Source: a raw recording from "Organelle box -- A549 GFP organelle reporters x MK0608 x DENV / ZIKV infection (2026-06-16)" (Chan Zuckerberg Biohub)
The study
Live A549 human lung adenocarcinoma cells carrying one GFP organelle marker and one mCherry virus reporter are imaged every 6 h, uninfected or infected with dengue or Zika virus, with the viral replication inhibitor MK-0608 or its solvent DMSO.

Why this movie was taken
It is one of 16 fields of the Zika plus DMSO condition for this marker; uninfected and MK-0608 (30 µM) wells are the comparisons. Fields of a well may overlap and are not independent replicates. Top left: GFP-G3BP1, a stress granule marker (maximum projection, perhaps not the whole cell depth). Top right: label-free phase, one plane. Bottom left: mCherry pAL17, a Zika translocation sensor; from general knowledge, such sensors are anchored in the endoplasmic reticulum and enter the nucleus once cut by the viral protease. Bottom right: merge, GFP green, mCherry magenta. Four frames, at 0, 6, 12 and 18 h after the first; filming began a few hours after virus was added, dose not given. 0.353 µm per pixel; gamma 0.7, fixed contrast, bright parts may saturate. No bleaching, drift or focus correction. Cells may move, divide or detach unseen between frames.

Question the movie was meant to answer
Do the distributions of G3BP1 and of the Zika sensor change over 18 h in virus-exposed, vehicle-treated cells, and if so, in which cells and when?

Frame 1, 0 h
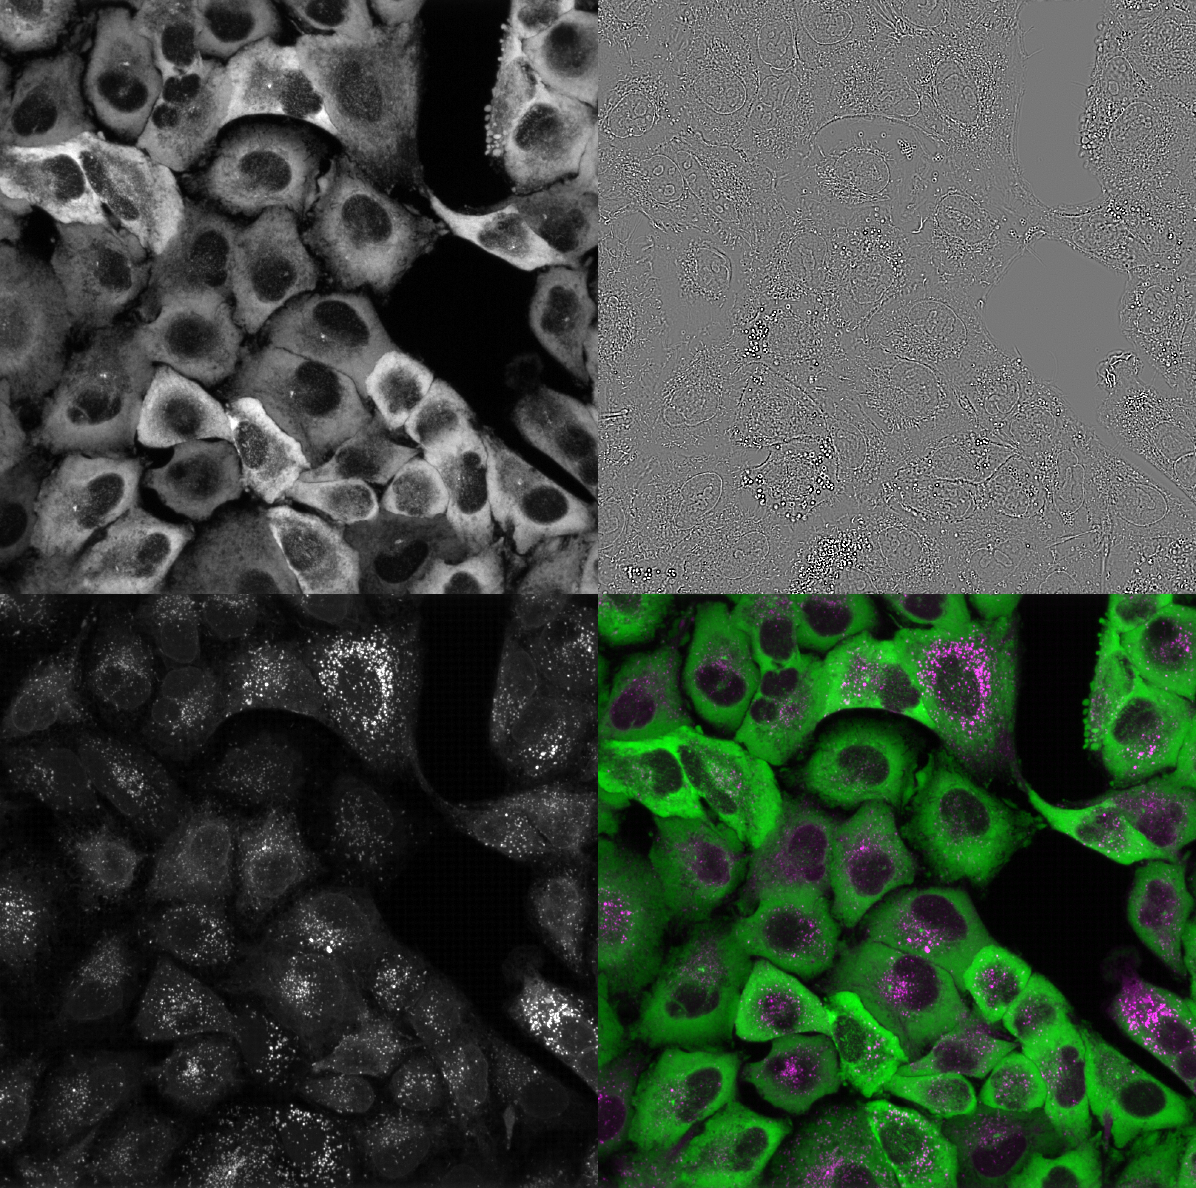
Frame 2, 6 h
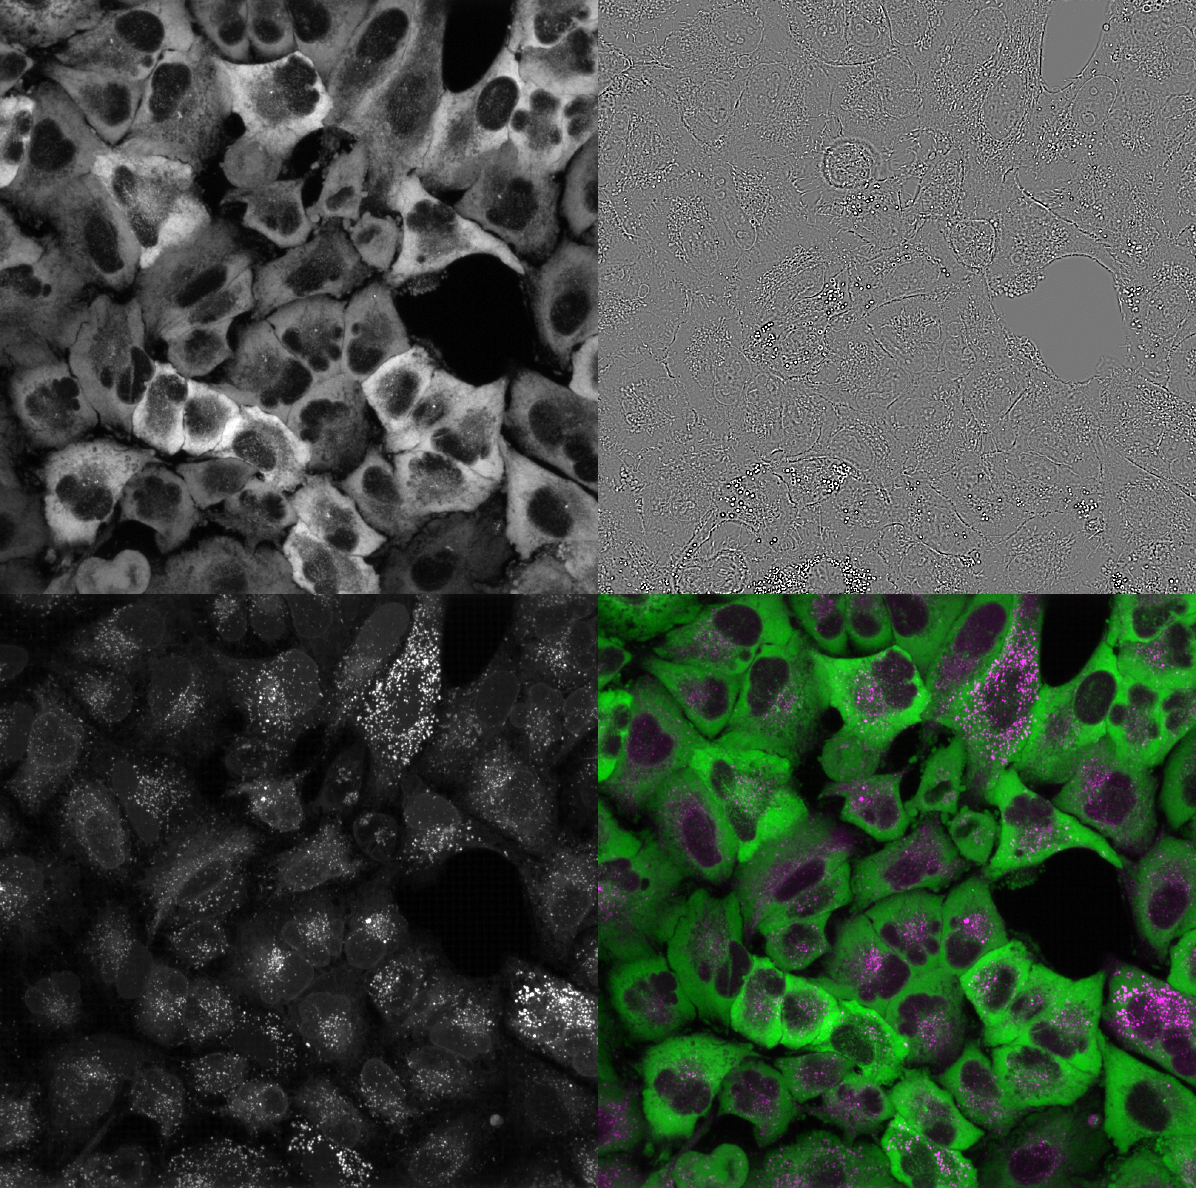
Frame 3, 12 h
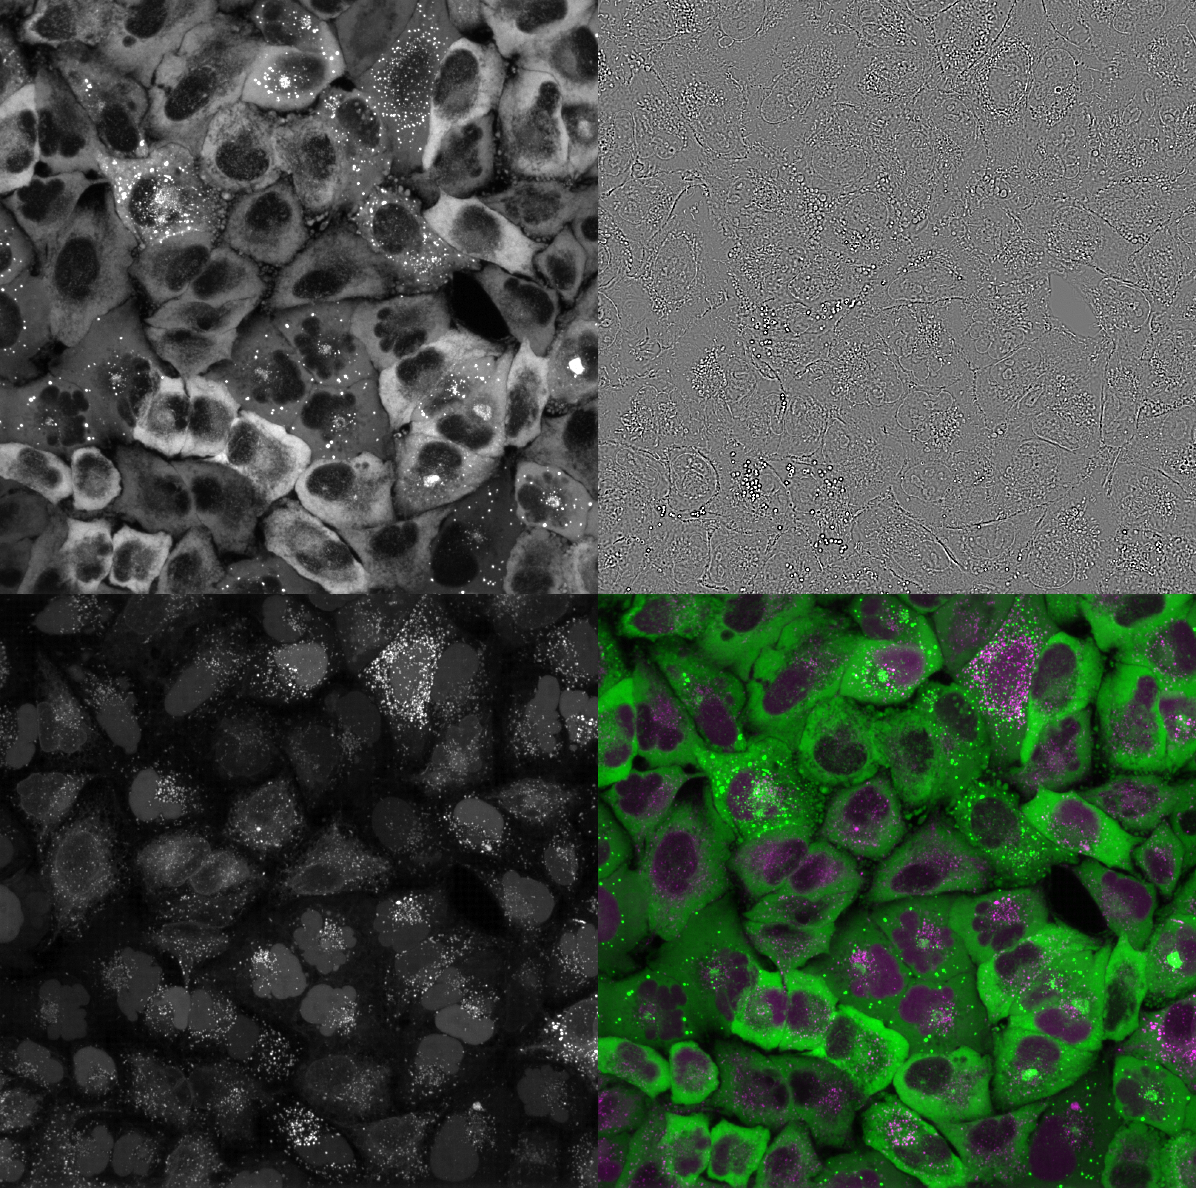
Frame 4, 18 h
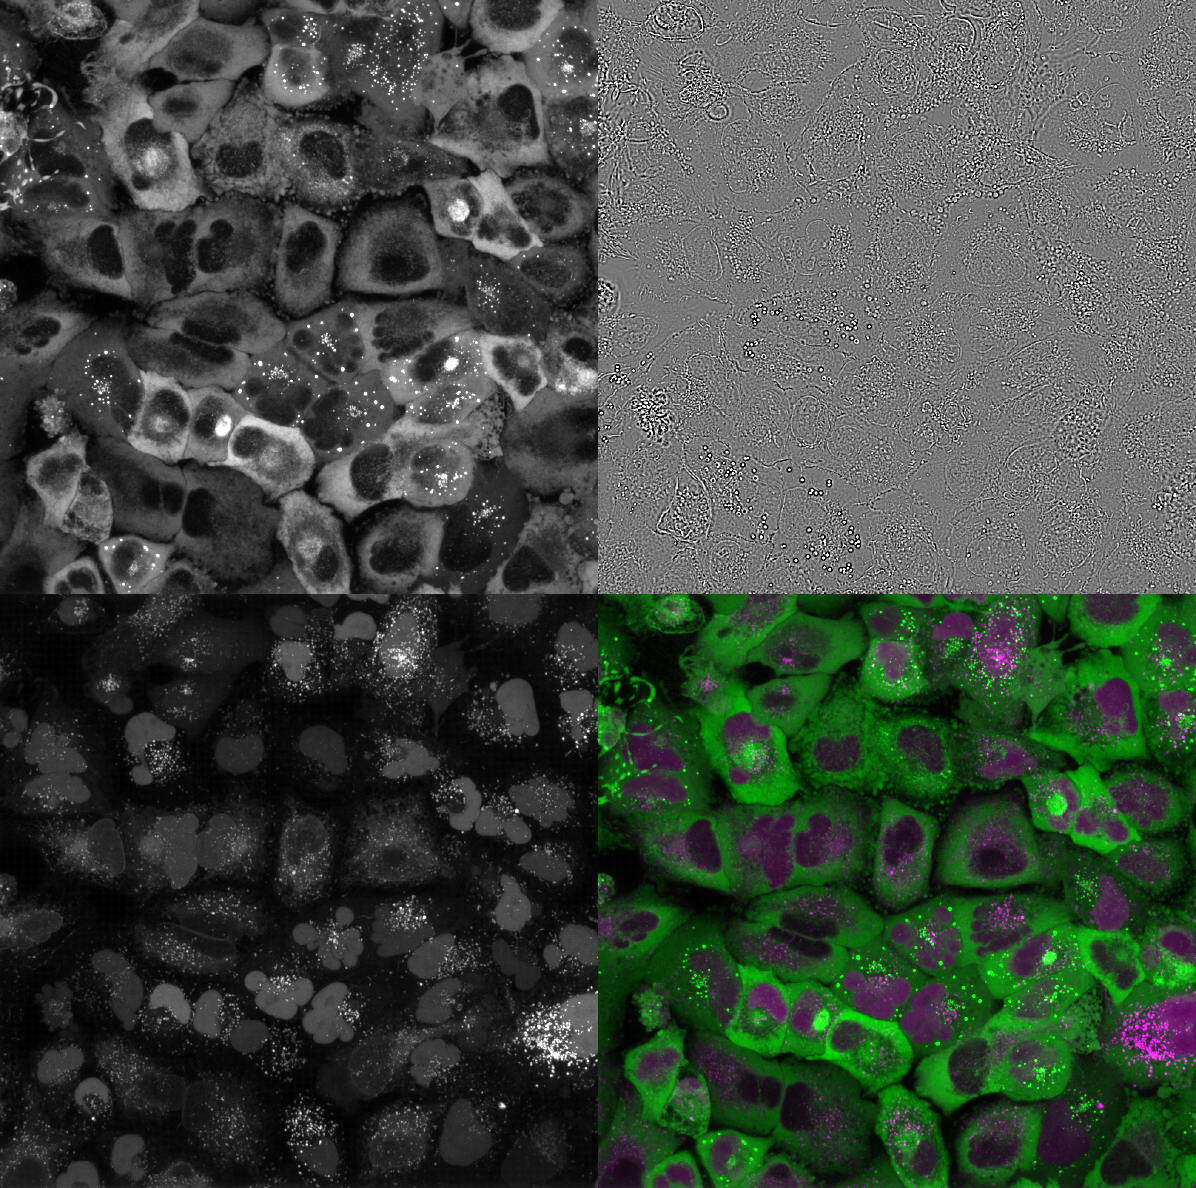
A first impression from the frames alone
Foci-crowded cell may exchange scattered G3BP1 foci for a juxtanuclear G3BP1 pocket as its nuclear sensor rises. Seen: at 12 h this cell is packed with small G3BP1 foci out to its edge. At 18 h a cell of similar G3BP1 brightness, slightly displaced, has smooth cytoplasm and a rounded juxtanuclear zone of G3BP1 and fine specks between sensor-filled nuclear lobes. Known: stress granules can form and dissolve repeatedly in other RNA virus infections, including hepatitis C virus, through PKR and phosphatase feedback. Inference: infected cells may pass through a foci phase that resolves while viral products keep accumulating, with G3BP1 then held near the presumed replication compartment. If so, many smooth, sensor-positive cells could be past an episode and a snapshot would undercount responders. Identity across six hours is not certain.

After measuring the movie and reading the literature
One Zika-exposed cell probably clears its G3BP1 foci
In a Zika-exposed lung cancer cell, a crowd of small G3BP1 clumps seen at 12 h was gone by 18 h in what is probably the same cell, with its infection sensor still on, but this was 1 of 46 clump-bearing cells followed, and the bright patch beside the nucleus did not clearly grow as the clumps went.

Tests that would settle this, denser tracking and stains for phospho-eIF2alpha, dsRNA or RNase L activity, cannot be run here. Everything below rests on four frames and one infected, untreated well.

G3BP1 gathers into granules when translation stalls. The reader saw a cell crowded with G3BP1 foci at 12 h and a smooth cell with a rounded juxtanuclear zone nearby at 18 h, and proposed that foci resolve as G3BP1 moves to a replication compartment.

The loss of foci is seen. Spots in the outline run 34, 22, 104 and 11; strictly thresholded, 1, 32 and 3 from 6 h on. Other foci in the 18 h frame stay sharp. The GFP is a maximum projection that may not span the cell, so foci leaving its range are not fully excluded. Identity is probable, about 80%: the cluster of large mCherry puncta keeps its count and upper height, and tested neighbours do not match. Against it, outlined GFP falls 26% and median puncta height changes.

The reader's exchange is not supported. Nuclear sensor rose about 2.7-fold between 6 and 12 h, as foci appeared, and only 20-25% more as they went. The juxtanuclear zone was no brighter at 18 h than at 12 h (means 0.35 and 0.37, peaks 0.64 and 0.71), though foci may inflate the 12 h value. Similar zones occur in other positive cells with or without foci.

Clearing was uncommon: 1 of 46 linked foci-bearing cells cleared, one thinned, 44 kept foci. Links are by eye and favour cells that stayed put; the spot count alone is weak, since 47-67% of random discs in Zika fields pass it. Other irregular-foci cells could not be linked, and one may have died. The count speaks against the idea that snapshots greatly undercount responders; briefer episodes are untestable.

Strict spots were few in the uninfected field opened (93, 72) and in the MK-0608 field at 18 h (106), against 484-819 in Zika fields. By eye a few MK-0608 cells still had foci, one irregular with nuclear sensor. Most persistent foci look spherical, resembling published RNase L bodies; that is unstained inference.

The record has no paper. The nearest opened work reports granules in 10% of fixed Zika-infected A549 cells, with G3BP1 not enriched in replication organelles; another reports none. Granule cycling is known for HCV and flaviviruses dissolve granules. What is left as new is loss of foci in one probable same live Zika-exposed cell.

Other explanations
1. Cell replacement (about 20%). The foci cell left or died and a smooth bright neighbour moved in. For: six-hour gap; a smooth bright lobed-nucleus cell at the left edge at 12 h is not clearly placed at 18 h; debris nearby; GFP and area drop. Against: that cell has 17 puncta of height 0.15 and nuclear sensor 0.084, versus 45, 0.245 and 0.155 at 18 h, and would have moved about 40 µm past others. It is cut by the edge, so not excluded.

2. Focus, projection or saturation artefact (about 5%). The maximum projection may not span the whole depth, so foci lifted out of range would vanish. Against: other foci and the target's own sensor puncta stay sharp at 18 h and the cell looks spread. Saturation would understate the 12 h foci.

3. Stress granules converted to RNase L bodies. For: RNase L shrinks granules and A549 cells make small spherical bodies. Against for this cell: few discrete foci at 18 h. The persistent round foci in other cells may be such bodies; unstained, so untested.

4. Generic stress as the cause of the foci (about 10%, compatible with the best explanation). For: occasional foci cells early, in C6_0 at 0 h and C6_15 at 6 h. Against: strict spots 93 and 72 in uninfected A6_0 at 12 and 18 h versus 484-819 in four Zika fields at 18 h. Zika+MK-0608 D6_1 gives 106, no clear excess over A6_0, yet by eye a few cells carry foci at 18 h, including an irregular-foci cell with nuclear sensor. Cell density differs between fields.

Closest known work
NEAREST OPENED: PMC10830107 (passages): fixed A549 cells, 10% of ZIKV-infected cells with stress granules at 24 h; G3BP1 not enriched in viral replication organelles; wild-type A549 cells make RNase L bodies in response to dsRNA. Same cell line and virus; fixed snapshots. Left as new here: loss of foci in one probable same live Zika-exposed cell.

PMC11962251 (review; passages): HCV-infected cells undergo oscillating granule assembly and disassembly (citing Ruggieri 2012, not opened); ZIKV prevents or limits granules. Same: reversible granules in infection. Differs: HCV; our cell shows one rise and fall.

PMC7008361 (passages): live imaging, RNase L shrinks preformed granules. Differs: dsRNA and pateamine A, not Zika.

PMC8857493 (passages): flavivirus NS4B with VCP-NPL4 dissolves granules near replication sites. Differs: mainly JEV; no single living Zika cell followed in passages read.

PMC11236161 (passages): ZIKV NS2B and PP1alpha block granules; no granules induced in HeLa or A549. Differs: fixed time points; these wells show many G3BP1 foci.

PMC6613768 (passages): ZIKV redistributes granule proteins; G3BP1 reported with envelope protein and in replication complexes. Differs: largely Huh7 per the passages; no live foci dynamics in the passages read.

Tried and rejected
Tests the claim needs that cannot be run: tracking at 10-30 min; stains for eIF2alpha-P, dsRNA, RNase L activity; independent wells.

- Focus loss, drift and saturation: judged unlikely; no 3D stack to settle it.
- Bleed-through of mCherry puncta into the pocket: unlikely, near-zero high-pass correlation.
- Field-wide dissolution at 18 h: rejected; strict spots 555 at 12 h, 501 at 18 h.
- Automatic retention count is weak: random 28 px discs reach 5 or more spots in 47-67% of positions in Zika fields at 18 h, and in 20-21% in uninfected ones. Retention therefore rests on eye-matched nuclei; cells that stayed put are favoured. Two of the 44 had only 3 spots at 12 h.
- C6_12 point (415,490), 9 to 1: zoom showed a smooth cell touched by neighbours' foci; dropped.
- Irregular-foci cells in the main field at (355,120) and (395,230), and in C6_15 at (410,435) and (500,50): not linked with confidence.
- C6_0 (220,450): foci 16 to 4, dim rim specks remain, nucleus curves round a rounded zone; counted as thinned.
- Zone-to-cytoplasm ratio 1.29, 0.79, 2.43, 1.72 depends on few sampling points, not used as proof.
- Phase was not informative.

